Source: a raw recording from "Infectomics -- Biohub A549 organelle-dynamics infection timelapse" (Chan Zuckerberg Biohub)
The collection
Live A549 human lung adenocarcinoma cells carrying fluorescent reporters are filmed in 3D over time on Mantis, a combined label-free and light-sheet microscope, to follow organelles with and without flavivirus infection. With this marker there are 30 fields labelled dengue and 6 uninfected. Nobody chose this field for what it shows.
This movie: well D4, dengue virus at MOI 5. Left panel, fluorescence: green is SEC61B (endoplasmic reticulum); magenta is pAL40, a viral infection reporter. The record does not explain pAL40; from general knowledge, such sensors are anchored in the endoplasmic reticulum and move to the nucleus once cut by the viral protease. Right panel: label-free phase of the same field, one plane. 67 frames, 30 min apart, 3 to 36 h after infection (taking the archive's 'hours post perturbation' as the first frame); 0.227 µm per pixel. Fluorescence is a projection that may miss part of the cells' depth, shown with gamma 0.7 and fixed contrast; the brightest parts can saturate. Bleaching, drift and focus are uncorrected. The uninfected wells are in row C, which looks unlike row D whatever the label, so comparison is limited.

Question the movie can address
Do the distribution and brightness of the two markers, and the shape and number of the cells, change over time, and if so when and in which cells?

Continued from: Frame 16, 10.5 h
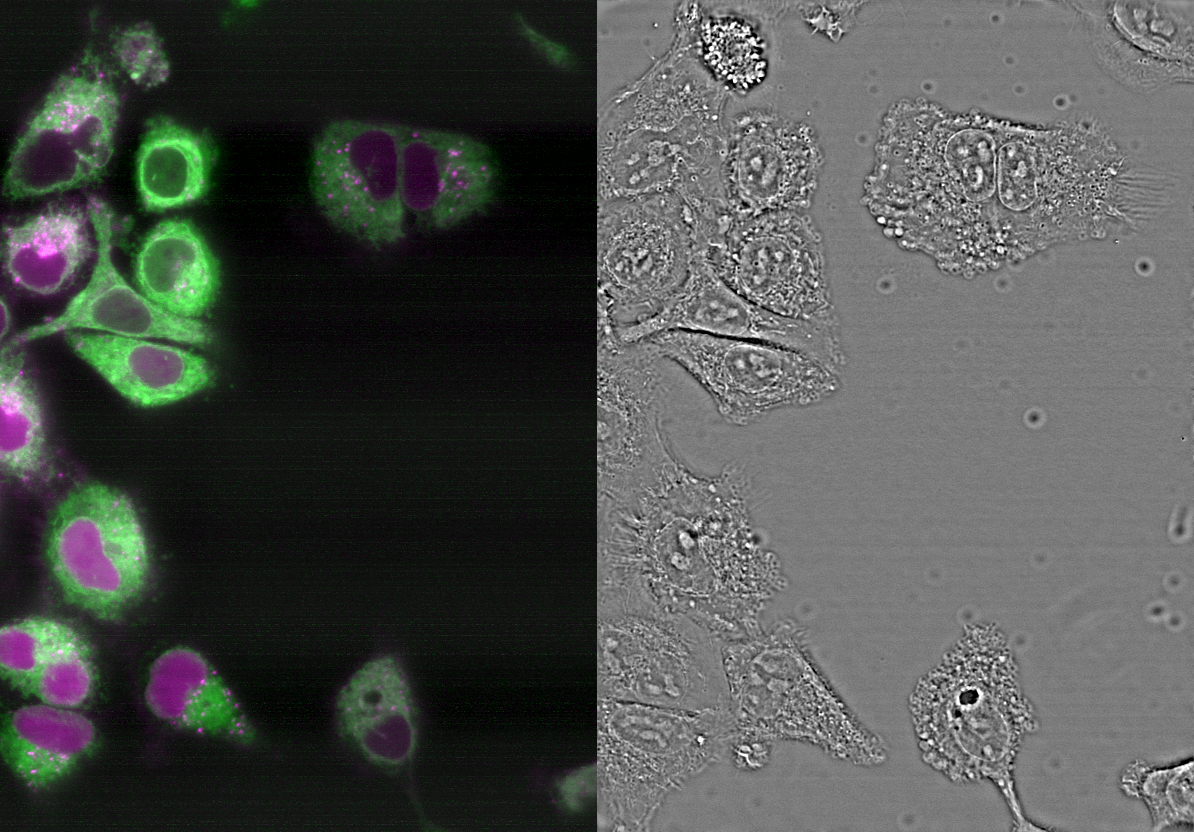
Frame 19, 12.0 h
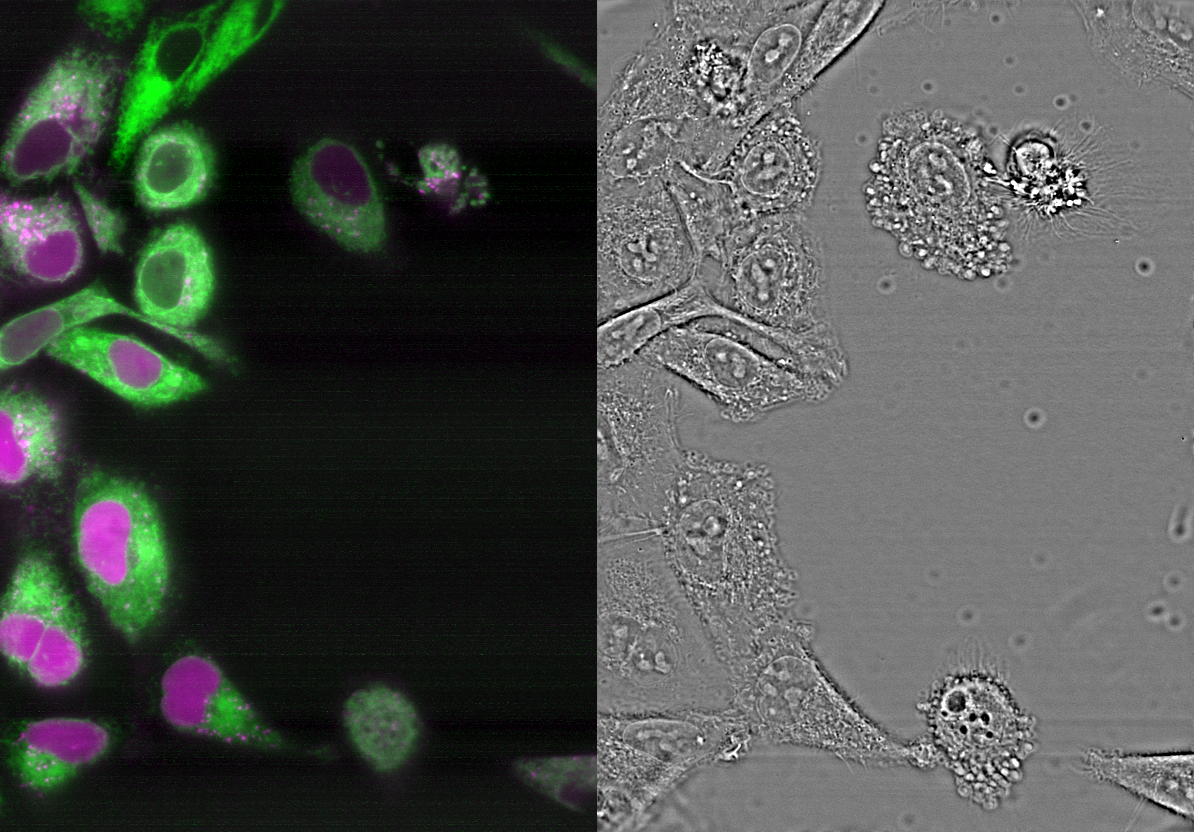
Viral protease activity becomes more likely in some cells, while one cell dies without the signal. In the undivided cell above the bottom group, nuclear pAL40 keeps brightening to 12 h although its nucleus stays broad, so narrowing alone explains the rise less well. The lowest of the four ER-bright daughters now gains nuclear pAL40 too, hours after division, while the upper two show little. That unevenness fits infection starting at different times, though reporter level may differ.

The right-hand paired cell collapses by 11.0 h, then remains as a blebbed, fragmented mass with retraction fibres marking its former spread, probably apoptosis. Its nuclear pAL40 was dim at 10.5 h, so this death isn't tied to detected protease. Its partner contracts, then partly respreads with an intact nucleus, still dim.

The isolated bottom cell rounds by 12.0 h, loses its tail and its pAL40-marked nucleus, and shows several vacuoles again. Its surface stays lobed and blebbed, unlike the smooth mitotic spheres seen earlier, so a contraction that buries the nucleus under thick ER is at least as likely as envelope breakdown; early death is possible.

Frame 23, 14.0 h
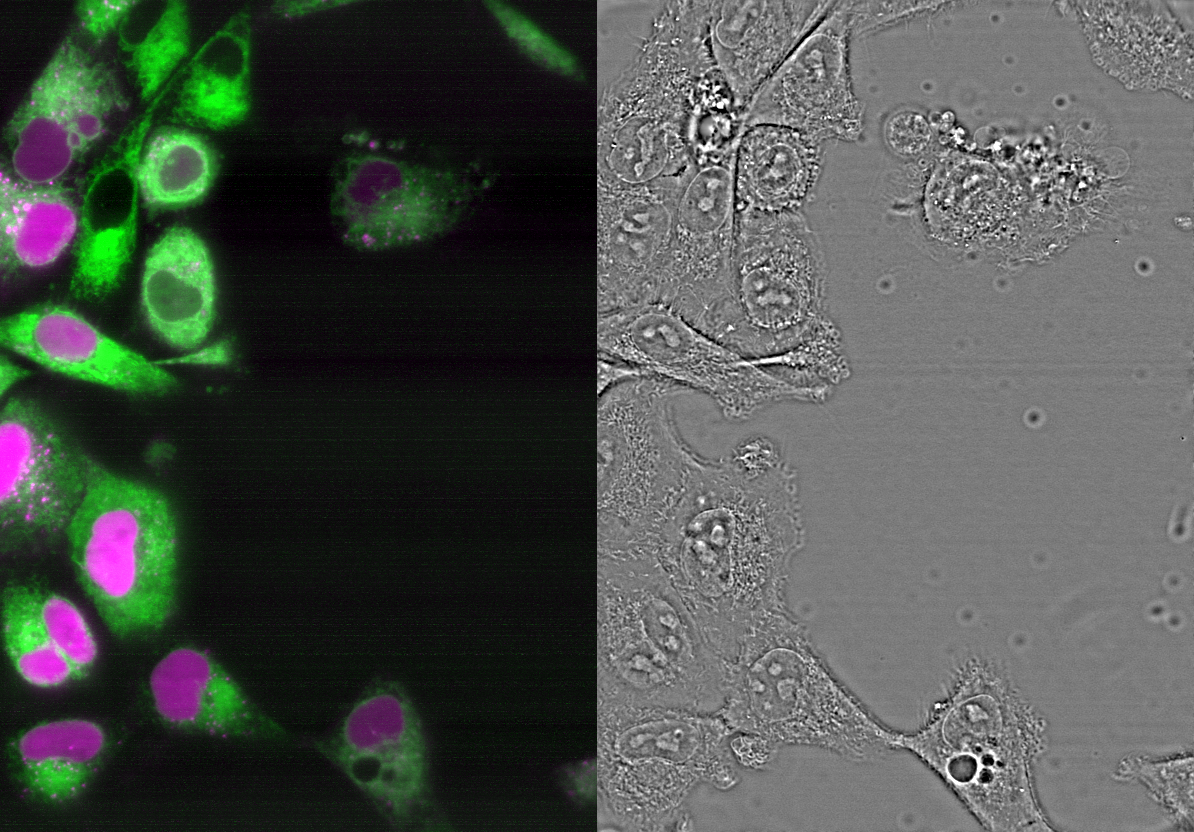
Viral protease activity probably spreads to more cells. In the puncta-rich cell left of the ER-bright daughters, nuclear pAL40 about doubles between 12.0 and 14.0 h. That cell divided at about 10 h, but the rise comes later than the half-hour refilling seen after earlier mitoses. The uppermost ER-bright daughter's nucleus also doubles, from a much lower level, while her sister just below shows no rise, which argues against a general brightness change. The puncta-rich cell's upper neighbour rises more slowly; its smaller pAL40-filled, ER-rimmed bodies are probably micronuclei or nuclear lobes, likely from earlier chromosome missegregation. SEC61B remains organised around nuclei, so the protease signal precedes any visible ER collapse.

The isolated bottom cell regains one pAL40-filled nucleus by 12.5 h and respreads undivided, so its rounding was probably transient contraction. Its vacuoles persist.

A SEC61B-rich cell lacking nuclear pAL40 squeezes downward between neighbours, its ER packed ahead of the nucleus. The second-lowest ER-bright daughter withdraws leftward until her nucleus is out of view, stretching her arm into a thread with ER left at the tip. The surviving paired cell loses its blebs and moves over its dead partner's remains; engulfment is possible but not shown.

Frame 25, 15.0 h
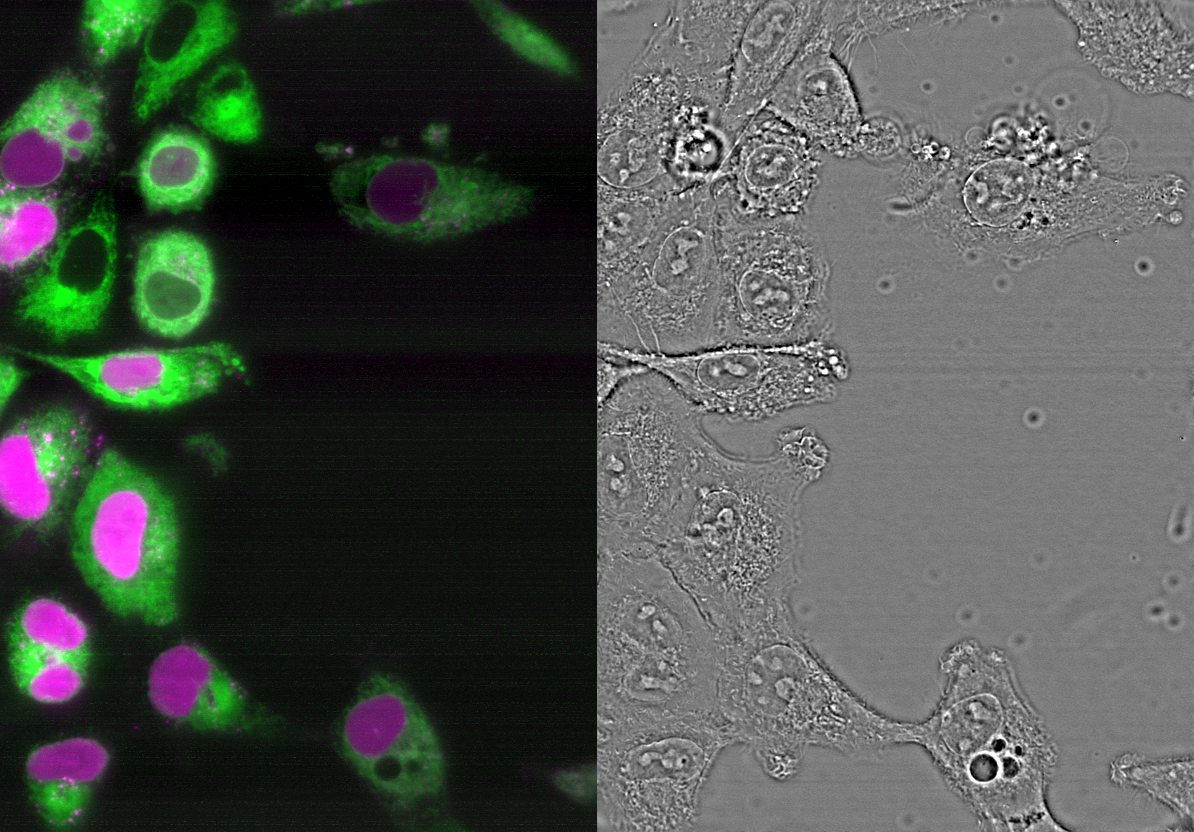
Infected-looking cells keep migrating normally, so the probable viral protease signal isn't yet disabling the cytoskeleton or ER. The lowest ER-bright daughter, with clear nuclear pAL40, moves her body and nucleus toward the open substrate. By 15.0 h she lies against the thread and ER-filled tip that her neighbour left behind, so the two cells' outlines overlap. The tip stays in place while the neighbour is away, so it is probably held by its own adhesions. SEC61B still fills the moving daughter and borders her nucleus.

The squeezing SEC61B-rich cell loses its long upper extension by 14.5 h, then broadens between its neighbours. Its ER is a looser mesh and its nucleus still lacks pAL40, so it is either uninfected or too poor in reporter to tell.

The surviving paired cell extends a new protrusion away from the colony, and its nucleus becomes a fuller oval. Much of its partner's debris remains at its upper edge, which weakens the case for wholesale engulfment. Its nucleus stays dim, but nuclear pAL40 keeps rising in the uppermost ER-bright daughter, the cell with suspected micronuclei and the vacuolated bottom cell. The probable protease signal is therefore still spreading between cells, though the brightest nuclei may be saturated.

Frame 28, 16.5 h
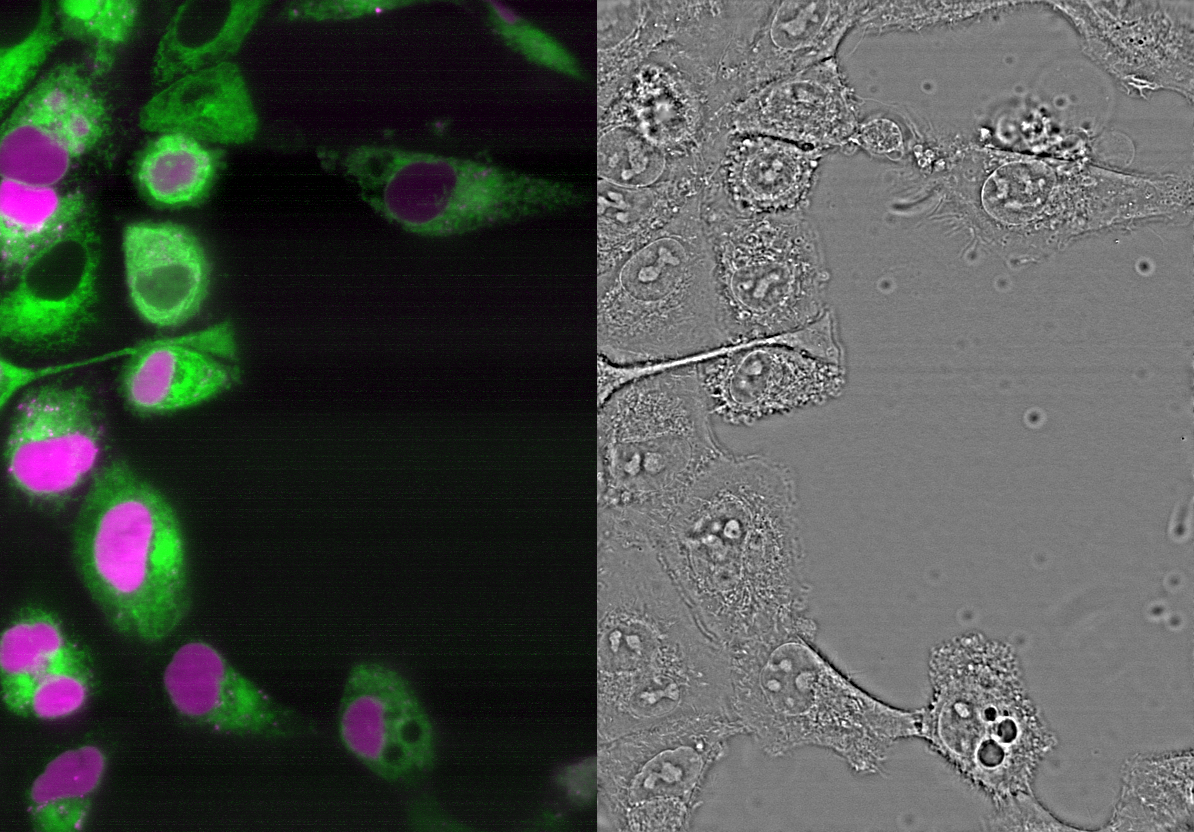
The ER begins to reorganise in the undivided cell with the strongest nuclear pAL40, the first change here that could reflect viral remodelling. Its SEC61B is spread fairly evenly at 15.0 h, then gathers into a dense patch in the nuclear indentation at 16.0 h, brighter still at 16.5 h. In other work, flaviviruses including dengue concentrate ER in perinuclear replication compartments (PMC10754076), so this order, protease signal first and ER condensation hours later, fits infection. Local thickening or ordinary ER crowding beside the centrosome could look similar. The cell stays spread, and no comparable patch forms in the pAL40-negative SEC61B-rich cell.

The lowest ER-bright daughter separates from the thread above her, which runs from her neighbour on the left to an ER-filled fan. The uppermost daughter's nucleus keeps gaining pAL40, probably protease activity that began later than in the lowest one.

The surviving paired cell lengthens away from the colony, leaving its partner's debris behind, which further weakens engulfment.

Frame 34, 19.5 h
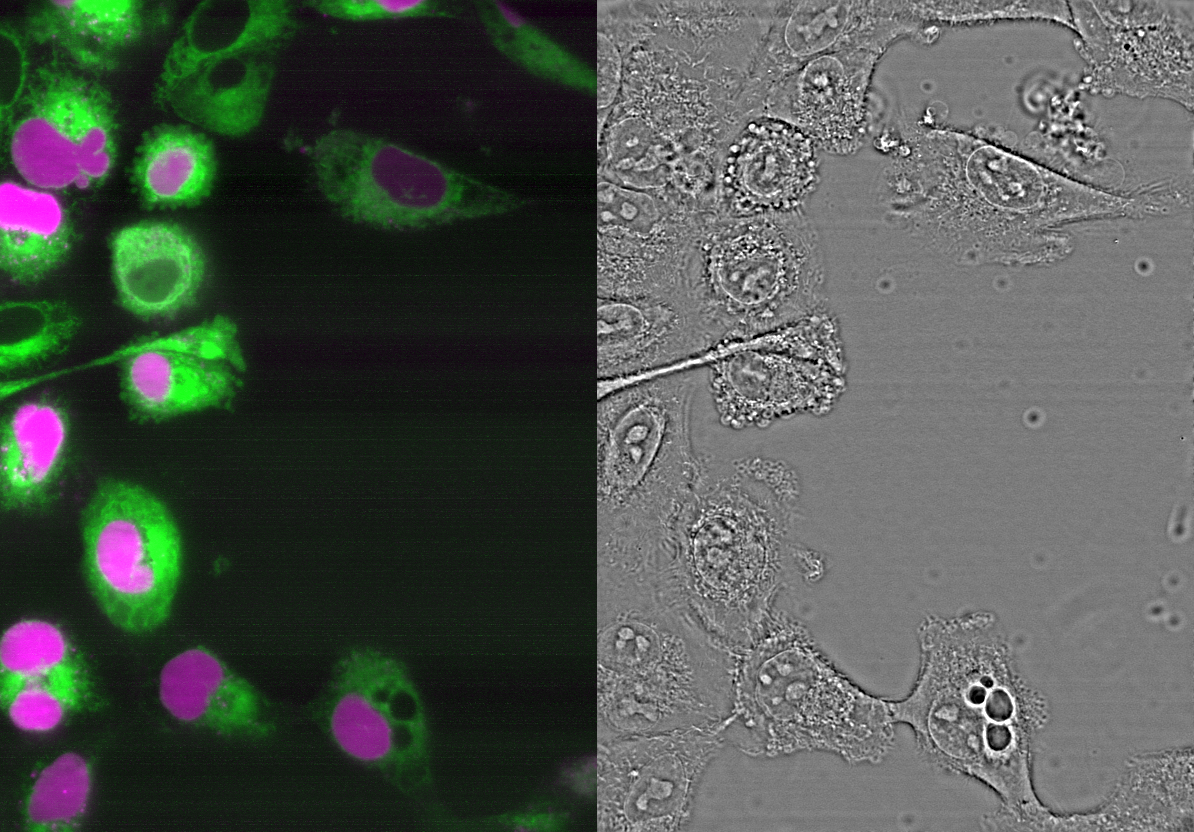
Perinuclear ER gathering now appears in more cells with strong nuclear pAL40, which strengthens viral remodelling as an explanation. In the lowest ER-bright daughter, SEC61B builds a dense patch beside the nucleus from about 17.0 h and keeps it. The puncta-rich cell below the thread gains one by 18.0 h as its nucleus becomes kidney-shaped. The pAL40-negative SEC61B-rich cell keeps a loose mesh. Centrosomal ER crowding is still possible, and a pAL40-poor ER knot also forms in the fan at the end of the thread, so such patches aren't specific to infection.

In the undivided cell the patch enlarges along the nuclear indentation, and by 19.5 h SEC61B also brightens around the rest of the nucleus. This cell contracts and leaves scraps at its edge, so thickening may explain part of that rise.

Blebs ring the ER-bright daughters, including the middle one with little nuclear pAL40, so they aren't tied to protease signal. The uppermost daughter's nuclear pAL40 rises strongly, while that of her middle sister does not, which points to protease starting in one sister only. The vacuolated bottom cell's nuclear signal, already raised by 15 h, climbs a little further, while the surviving paired cell stays dim.

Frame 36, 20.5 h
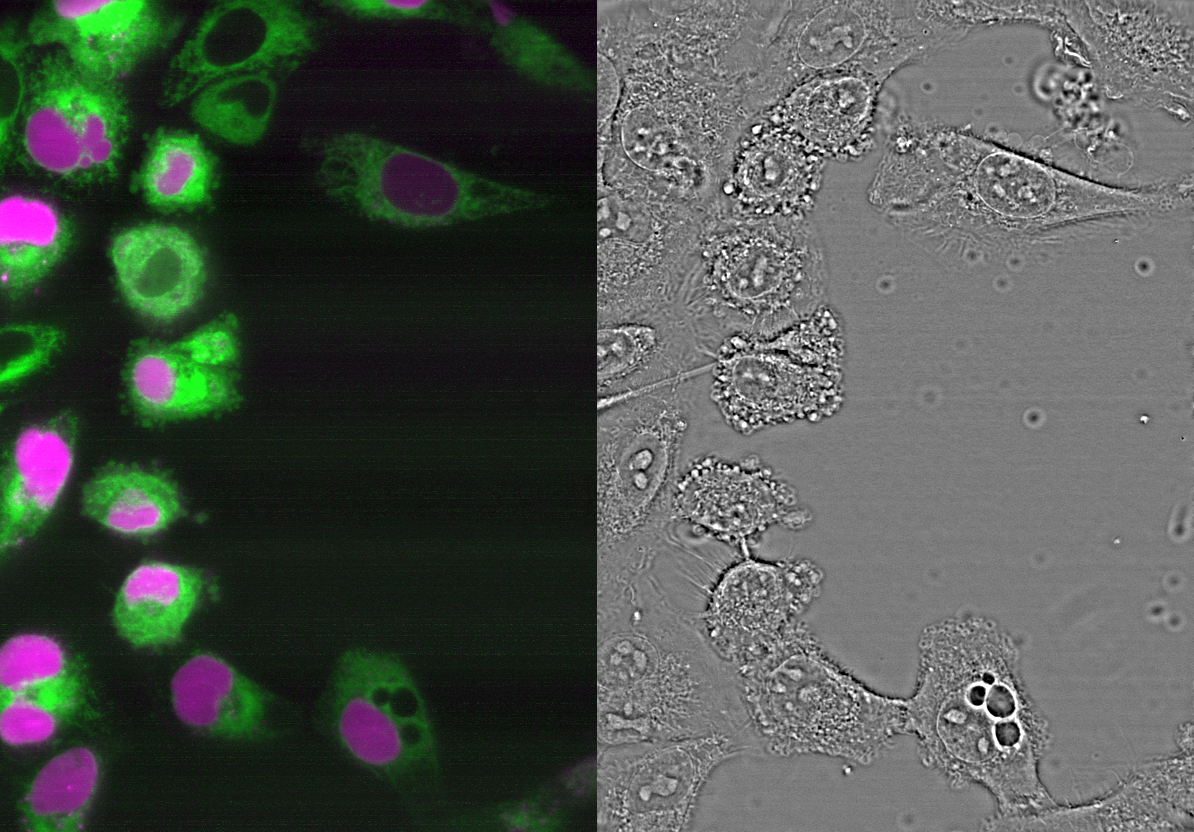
The undivided cell with the strong pAL40 signal goes through mitosis, so probable viral protease activity has not stopped it dividing. At 20.0 h it is round with retraction fibres, a probable metaphase plate, and SEC61B in curved sheets, thickest on one side. pAL40 spreads to the cell margin beyond the ER, as a soluble pool would after the nuclear envelope opens. By 20.5 h two blebbing daughters share a bridge, and pAL40 is concentrated in both nuclei, probably by rapid reimport. This confirms mobility, not how the fragment was made. The contraction and wider SEC61B brightening at 19.5 h were probably preparation for mitosis. The dense patch formed about four hours before rounding, and its side is still the thickest at metaphase, so mitosis alone doesn't explain it.

The thread to the ER-filled fan loses its visible SEC61B by 20.5 h, but phase contrast still shows a continuous strand. ER probably drains from the link while the fan stays attached. A pAL40-poor cell above the ER-bright daughters contracts and blebs, again without protease signal.

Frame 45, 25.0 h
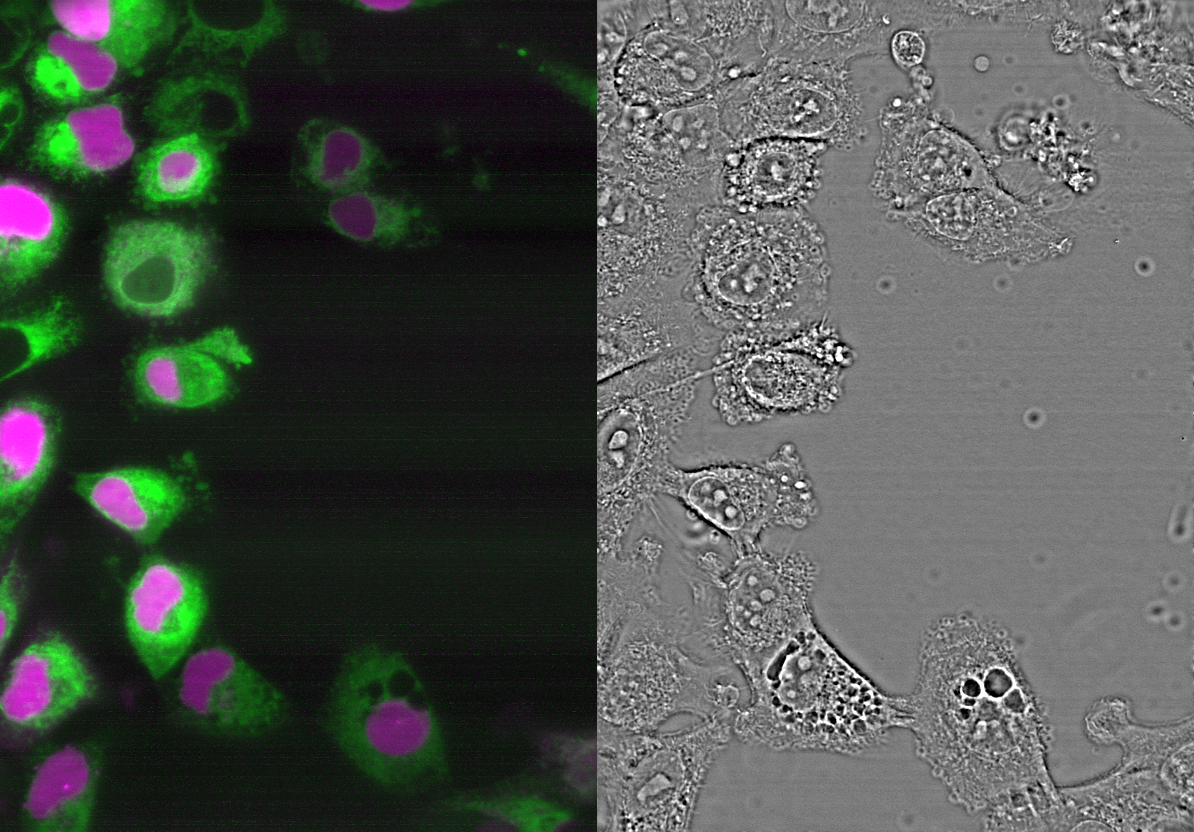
Cells are still dividing up to 25 h, so the probable viral protease signal has not stopped the cell cycle. The cell with suspected micronuclei rounds by 21.5 h, shows a metaphase plate at 22.0 h and is two cells by 22.5 h. Its daughters lack the separate small bodies but get lobed nuclei, with SEC61B gathered beside them. A strongly pAL40-positive binucleate cell at the lower left rounds at 24.5 h, with ring-like ER, retraction fibres and dispersed pAL40, as in mitosis. By 25.0 h one compact pAL40-filled nuclear body has re-formed; a second daughter may lie outside the field. The dim surviving paired cell rounds at 23.5 h and is two cells by 24.5 h. Its pAL40 disperses while round, then returns only dimly to both nuclei, so division alone doesn't make a nucleus bright.

The colony-edge cell touching the vacuolated one fills with many vacuoles between 24.0 and 25.0 h while staying attached, and its SEC61B turns mottled. Endosomal swelling, macropinocytosis or ER dilation could do this. It holds nuclear pAL40, but one cell doesn't tie vacuolation to dengue.

A cell at the top right blebs at 21.5 h and is in fragments by 22.0 h, probably by apoptosis. A pAL40-filled nucleus lay against its SEC61B from about 16 h, and its fragments carry pAL40 apart from SEC61B, so this death probably follows the protease signal. SEC61B faintly refills the fan's thread at 22.5–23.5 h.

